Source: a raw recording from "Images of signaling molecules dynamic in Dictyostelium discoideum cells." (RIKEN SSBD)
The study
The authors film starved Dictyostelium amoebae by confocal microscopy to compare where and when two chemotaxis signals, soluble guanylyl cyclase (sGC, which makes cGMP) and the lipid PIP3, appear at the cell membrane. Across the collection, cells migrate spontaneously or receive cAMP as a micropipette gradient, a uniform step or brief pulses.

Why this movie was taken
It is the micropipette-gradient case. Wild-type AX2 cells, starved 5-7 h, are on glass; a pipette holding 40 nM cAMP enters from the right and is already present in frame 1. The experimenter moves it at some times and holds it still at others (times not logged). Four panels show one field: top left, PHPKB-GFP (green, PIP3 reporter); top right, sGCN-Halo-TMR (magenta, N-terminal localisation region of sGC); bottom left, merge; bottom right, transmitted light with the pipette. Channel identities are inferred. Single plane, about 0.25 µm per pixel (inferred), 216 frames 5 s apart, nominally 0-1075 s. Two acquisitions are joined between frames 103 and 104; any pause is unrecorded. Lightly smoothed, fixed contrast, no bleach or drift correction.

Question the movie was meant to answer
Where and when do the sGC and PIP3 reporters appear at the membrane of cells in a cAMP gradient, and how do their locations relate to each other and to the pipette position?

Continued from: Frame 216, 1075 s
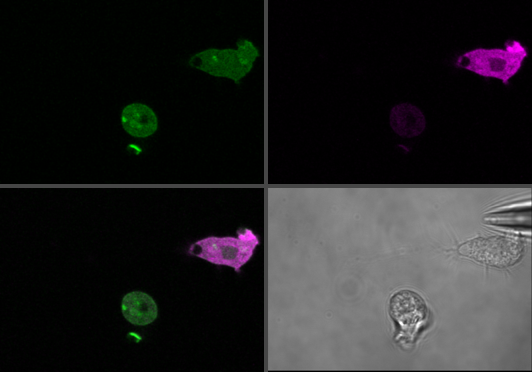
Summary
Starved Dictyostelium cells steer by comparing cAMP receptor activity around their surface. In other work, Ras and PI3K convert this into PIP3 and protrusion at the front, guanylyl cyclase protein at the front also aids orientation, and its product cGMP supports myosin II and a stable polarity axis [PMC2729408, PMC7877599].

The cell nearest the pipette was polarised at 0 s, and moving the cAMP source repeatedly reassigned its front. PIP3 reporter switched flanks (45-120 s), invaded the former tail (125-150 s), then returned to source-exposed membrane (165-240 s). Old and new fronts often coexisted before one lost PIP3, suggesting local feedback plus competition. With the source nearly still apart from a few short withdrawals, the cell settled into one axis and crawled toward it at roughly 3 µm/min (about 250-545 s), yet PIP3 came and went. When the source moved again, the cell mostly turned its existing front, but a flank could still be activated (900-950 s).

The second cell produced PIP3 ruffles, cups and rings facing many directions, rounded repeatedly and ended within about 1-2 µm of where it began. Its activity looks largely macropinocytic or spontaneous.

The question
Partly answered. Both reporters are enriched on newly active, usually recently source-exposed membrane in the cell nearest the pipette (45, 110, 215-220 and 710 s). PIP3 trails the moving source by about 5-10 s (205-215 s) to 25 s (725-750 and 905-930 s). Averaged over its new fronts, the two reporters rise in the same 5 s frame, but when a front retires sGCN fades more slowly than PIP3. It therefore remains at PIP3-poor ends (85, 150, 220 s) and along fronts during PIP3 dips (300, 450, 655 s). Both can also vanish from the edge in this plane (about 420, 695 and 925 s). In the second cell the separation runs the other way: a PIP3 body ringed by sGCN at 90-95 s has lost the sGCN by 105 s with PIP3 undiminished, and the cup closing at 730-735 s does the same by 765 s. The two localisations are related but separable in both directions.

Which arrives first is unresolved below 5 s, and pipette moves are unlogged. Only one cell clearly follows the source, the second has dim sGCN, and sGCN does not report cGMP production.

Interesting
1. sGCN outlasts PIP3 in retiring lobes (85, 120, 160 s) but leaves closed PIP3 vesicles first. Both would follow if it marks cortical actin. In other work sGC sits in F-actin-rich protrusions and needs its N-terminus and F-actin to do so [PMC7877599]. In this dataset's low-dose latrunculin movie sGC closely tracks remaining F-actin, and unstimulated cells carry sGCN on pseudopods with little PIP3. Thickness explains only part: at sGCN-rich, PIP3-poor edges the PIP3 reporter is raised much less than sGCN (about 1.2 against 1.5 times the interior). Fairly sure of the pattern, moderately of the cause. Test by filming sGCN with an F-actin reporter during pipette moves, with PI3K inhibition.

2. PIP3-rich concavities close into loops, discs and rings (590-630 and 720-765 s in the second cell; 180-200 s in the first). Not every one closes: the first cell's concavity at 400 s stayed open as a forked front while small vesicles appeared behind it. Macropinocytosis may compete with chemotactic fronts for PI3K activity. Fairly sure these are cups, unsure about competition. Test with fluorescent dextran, volumetric imaging and cells with reduced macropinocytosis, such as PI3K mutants, which would also affect fronts.

3. PIP3 dims near the source without a matching move away (850 s), while the dip at 300 s followed a withdrawal from about 5 to 9 µm and partly recovered with the pipette held still. Excitable cycles or adaptation could explain this; Ras and PIP3 are excitable without any external cue [PMC6432713]. Moderately sure of the dips in this plane; fronts outside it could be missed, as in the second cell at 1075 s. Test with a fixed, dye-calibrated gradient, Ras and PIP3 reporters, and fast volumetric imaging.

